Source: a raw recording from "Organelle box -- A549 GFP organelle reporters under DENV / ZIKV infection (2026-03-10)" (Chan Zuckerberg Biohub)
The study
Live A549 human lung adenocarcinoma cells, each well carrying one GFP-tagged organelle marker (NPM1, H2BC21, ACTB, SLC3A2 or G3BP1), were imaged in 3D every 6 h on a spinning-disk confocal, in two uninfected wells, a Dengue-infected well and a Zika-infected well.

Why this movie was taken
It is one of 16 G3BP1 fields from the Zika-infected well D5, part of a systematic collection and not chosen for an event. Left panel: GFP-tagged G3BP1, a marker for stress granules, as a maximum projection that may not span the full cell depth (gamma 0.7; the brightest parts can saturate). Right panel: label-free phase of the same field, one plane, reconstructed from brightfield. Scale 0.353 µm per pixel. There are only 4 frames, at 0, 6, 12 and 18 h after the first; filming began a few hours after virus was added, exact delay and dose not given. No channel shows which cells are infected. Cells can move, divide or detach unseen between frames. Bleaching, drift and focus are uncorrected. Other fields, from this well and from the Dengue and uninfected wells, share marker, layout and contrast; fields of one well may overlap and are not independent replicates.

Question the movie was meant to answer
Does the distribution or brightness of G3BP1, or the appearance of the cells, change over 18 h in a Zika-infected well, and if so, when and in which cells?

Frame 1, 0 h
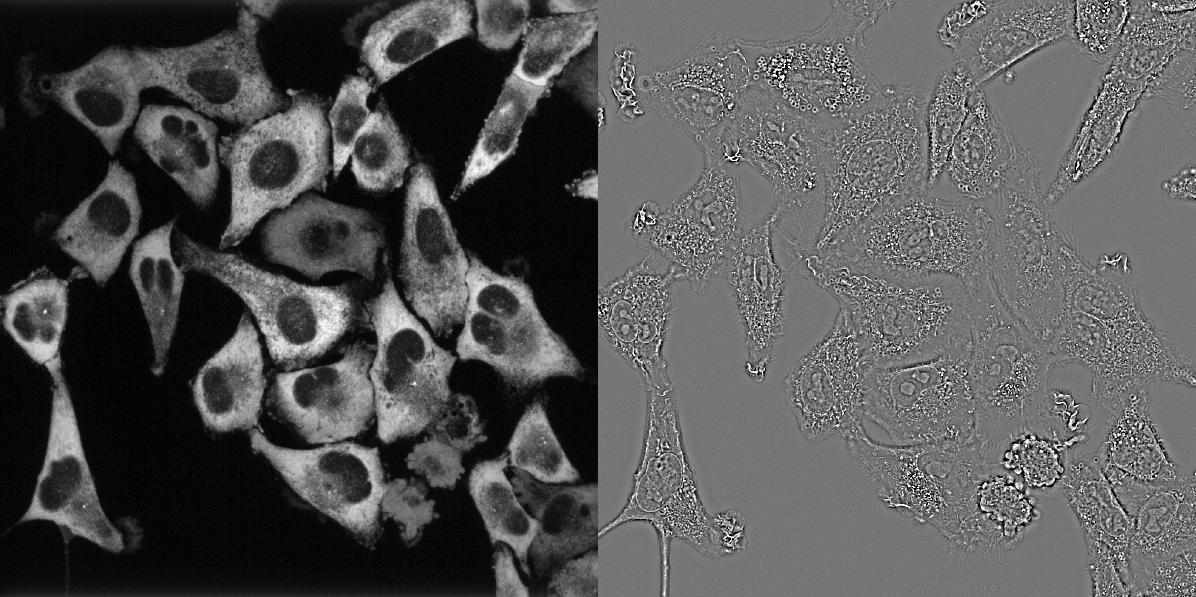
These A549 lung epithelial-type cells carry GFP-tagged G3BP1, a cytoplasmic RNA-binding protein that helps decide what happens to mRNAs when translation stalls. In unstressed cells G3BP1 is dispersed. When eIF2α phosphorylation, for example by the double-stranded RNA sensor PKR, releases mRNAs from ribosomes, G3BP1 binds the exposed RNA and condenses with it into stress granules. Zika virus replicates its RNA on remodelled ER membranes, and in other work it often restrains granule assembly, partly through its capsid protein, which associates with G3BP1 (PMC6613768). The movie therefore asks whether G3BP1 condenses, is redistributed, or stays dispersed as infection proceeds.

At this point nearly every cell is in the dispersed state: G3BP1 fills the cytoplasm with a fine-grained texture and is largely excluded from the nuclei. A few cells hold one or a few tiny bright puncta, some beside an indented nucleus. Uninfected cells of the same line carry similar puncta, so they are a resting feature rather than a stress response. One central cell is much dimmer than its neighbours, probably from lower tagged-protein expression. Several cells have lobed or paired nuclei, which may simply reflect aneuploid A549 biology. Most are spread and attached, with nucleoli visible in phase. Two rounded, blebbed bodies of nearly equal size lie side by side; they could be dying cells, or two sisters still blebbing after division. Nothing here identifies infected cells.

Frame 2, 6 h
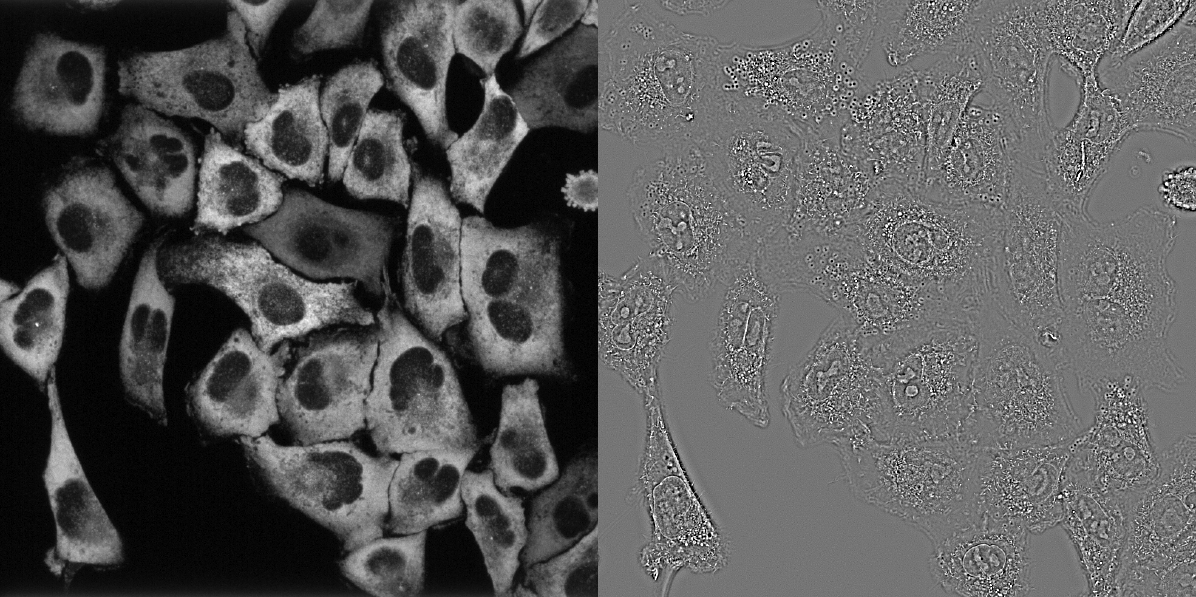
Six hours on, G3BP1 remains soluble: it still fills the cytoplasm and is depleted from nuclei, so no broad stress-granule response is visible. In the cell with the indented nucleus below the dim cell, the bright puncta have faded to faint specks near the indentation, while a cell near the left edge still has one bright punctum and the binucleate cell shows a few faint specks. This fits small, transient foci or changes in focal depth. A young infection would also look like this: in other work on Zika-infected A549 cells, eIF2α phosphorylation appeared only after 12 h of infection (PMC10653888). Viral restraint of granules, or no infection, remain possible.

The population is mostly spreading and growing, as uninfected fields do over the same interval. The binucleate cell is broader and flatter, which could itself lower its G3BP1 signal per area. Where one large cell sat above the dim cell, two smaller cells with bright G3BP1 and scalloped edges now lie, probably daughters of an unseen division. The dim cell stays dim, supporting low tagged-protein expression. Both blebbed bodies are gone and two intact, spread cells now occupy that area. The bodies may therefore have been sisters that flattened after division, although dead cells could have detached and neighbours moved in. Round vesicles in some cells were already present at 0 h, so they are not specific evidence of Zika.

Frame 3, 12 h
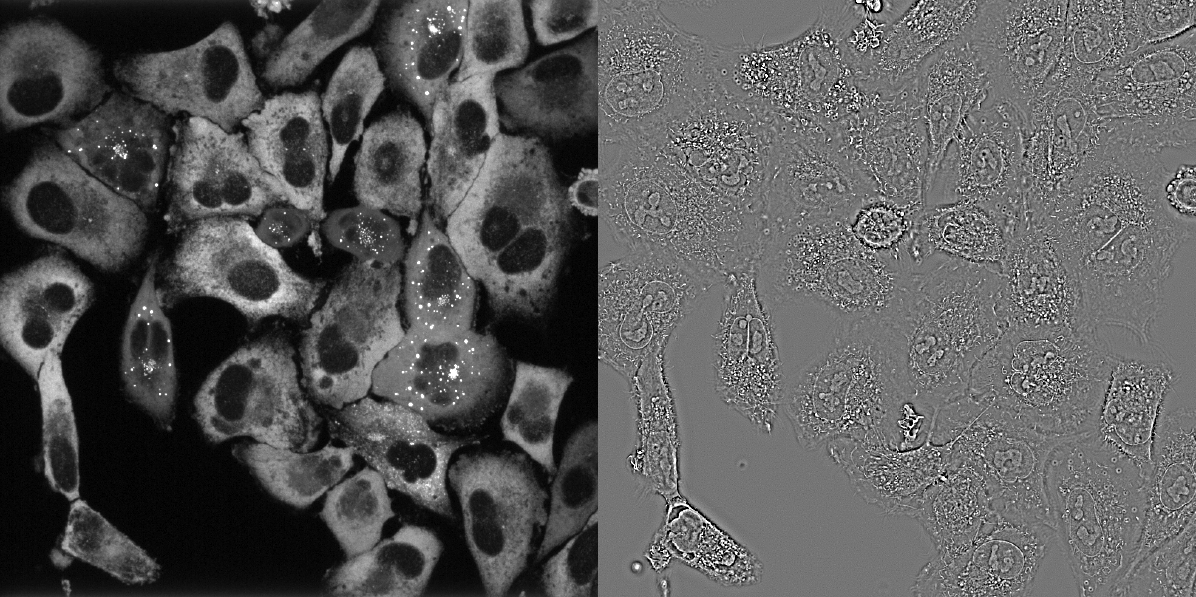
G3BP1 condensation has begun, but only in some cells. About seven or eight now hold many bright G3BP1 foci, mostly round and near 1 µm across, while directly touching neighbours remain dispersed, so the trigger appears to act within individual cells rather than across the field. Uninfected fields show no such cells at this time. In the strongest responders the background cytoplasm is smoother and dimmer, as expected if soluble G3BP1 is drawn into condensates, although a granule-free binucleate cell at the left edge has dimmed about as much, so dimming alone proves little. Foci also cluster beside the nucleus, probably through microtubule transport or local RNA supply.

Viral double-stranded RNA activating PKR is a plausible cause, since PKR drives eIF2α phosphorylation in Zika-infected A549 cells (PMC10653888), and would mean any viral restraint is incomplete in these cells. The foci need not all be classical stress granules: when double-stranded RNA activates RNase L in A549 cells, G3BP1 gathers in small, spherical bodies that form without PKR (PMC7008361). This marker alone cannot separate the two. Many brighter cells lack granules, so high tagged-protein expression alone does not explain them.

Two small, compact, dim granule-bearing cells replace the dim cell, probably its daughters. The cell with the indented nucleus below it probably became the most heavily granulated one.

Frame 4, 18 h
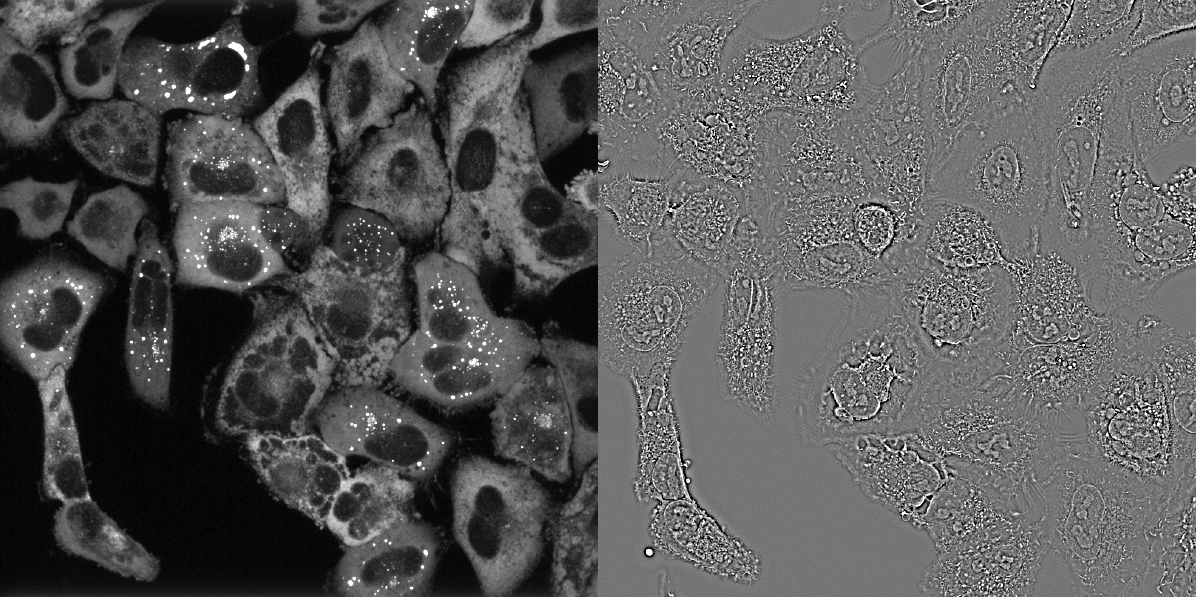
G3BP1 condensation has spread from about seven or eight cells to about a dozen, consistent with individual cells crossing a stress threshold at different times. Newly recruited cells include the bright one left of the two dim daughters and the cell above it, the binucleate cell at the left edge, and an upper cell whose G3BP1 is gathered into large foci and thick arcs along the nucleus, probably by condensate fusion or clustering. The dim daughters and the heavily granulated pair still hold foci, so their stress is sustained or recurring. The multinucleate upper-left responder has lost most of its foci, suggesting that assembly can reverse.

A second state has appeared: at least three lower cells contain large G3BP1-free vacuoles around the nucleus, with matching outlines in phase, but few or no granules. Zika causes ER-derived vacuolation and a paraptosis-like death in other infected cells (PMC6971992), so these may be infected cells in which granules are suppressed, though general ER stress could also explain them. These vacuoles far exceed the vesicles noted earlier. The two states are not strictly separate. The upper-left cell that lost its foci now has patchy G3BP1 and a bright-edged vacuole in phase, and a newly recruited cell at the right edge holds foci within mottled, probably vacuolating cytoplasm. Some cells may therefore pass from condensation to vacuolation. Several touching cells, including the large binucleate one, remain dispersed.

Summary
G3BP1 is soluble in the cytoplasm while mRNAs are being translated. When translation initiation stalls, it binds the released RNA and condenses into stress granules. At 0 and 6 h nearly all these cells kept G3BP1 dispersed, with only rare tiny puncta like those in uninfected cells, while most spread and some probably divided. By 12 h about seven or eight cells had many bright foci, often over a smoother, dimmer cytoplasm, as expected if soluble G3BP1 had been drawn in. By 18 h about a dozen had them. Some cells held foci at both times, one lost most of its foci, and one gathered G3BP1 into thick arcs beside its nucleus. From 12 h touching neighbours differed, so the switch appears to be made cell by cell. Also at 18 h, at least three lower cells had large G3BP1-free vacuoles but few granules. Viral double-stranded RNA activating PKR could explain the granules, RNase L activation could explain the small round ones (PMC7008361), and ER remodelling the vacuoles. None of these mechanisms is visible here.

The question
The movie answers partly. G3BP1 distribution clearly changes: it is dispersed at 0 and 6 h, condensed in a minority at 12 h, and in more cells at 18 h. Onset therefore lies between 6 and 12 h of filming for the first responders and between 12 and 18 h for later ones, which fits the late, PKR-dependent eIF2α phosphorylation reported in Zika-infected A549 cells (PMC10653888). Cell appearance also changes, most clearly as vacuolation at 18 h, seen in both G3BP1 and phase. Three uninfected fields from two wells showed neither change, while another field of the Zika well showed both and a Dengue field showed the foci. The changes therefore go with the infected wells. Brightness is less conclusive: typical signal fell about 22% over 18 h here, but also 9 to 17% in the uninfected fields, so spreading or bleaching explains much of it. The movie cannot show which cells are infected or that Zika caused either change in a given cell. That needs an infection marker, and more than one well.

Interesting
1. Granules and large vacuoles dominate in different cells, but the states overlap. The probable precursors of the most vacuolated cells lacked obvious granules at 12 h, although one already had smaller G3BP1-free holes. Yet the upper-left cell had granules at 12 h and few foci with a vacuole at 18 h, and a right-edge cell had foci in mottled cytoplasm. Successive infection stages now seem as likely as alternative outcomes. Confidence is moderate, because six-hour gaps could hide brief granules. Imaging every 10 minutes with an ER marker, then staining for Zika NS3 and double-stranded RNA, would test this.

2. The two dim cells, probably sisters, both carry granules at 12 and 18 h. They may have inherited a shared infection or stress state, and their low signal argues against tagged-protein excess as the sole trigger. Confidence is moderate because the division was unseen. Lineage tracking and comparison of sisters with unrelated neighbours would test it.

3. The cell with arcs of G3BP1 is probably the one packed with round vesicles in phase from 0 to 12 h. Lipid stores or organelle crowding might shape its condensates, but this is one cell and a weak inference. Lipid-droplet staining, photobleaching recovery and microtubule disruption would help.

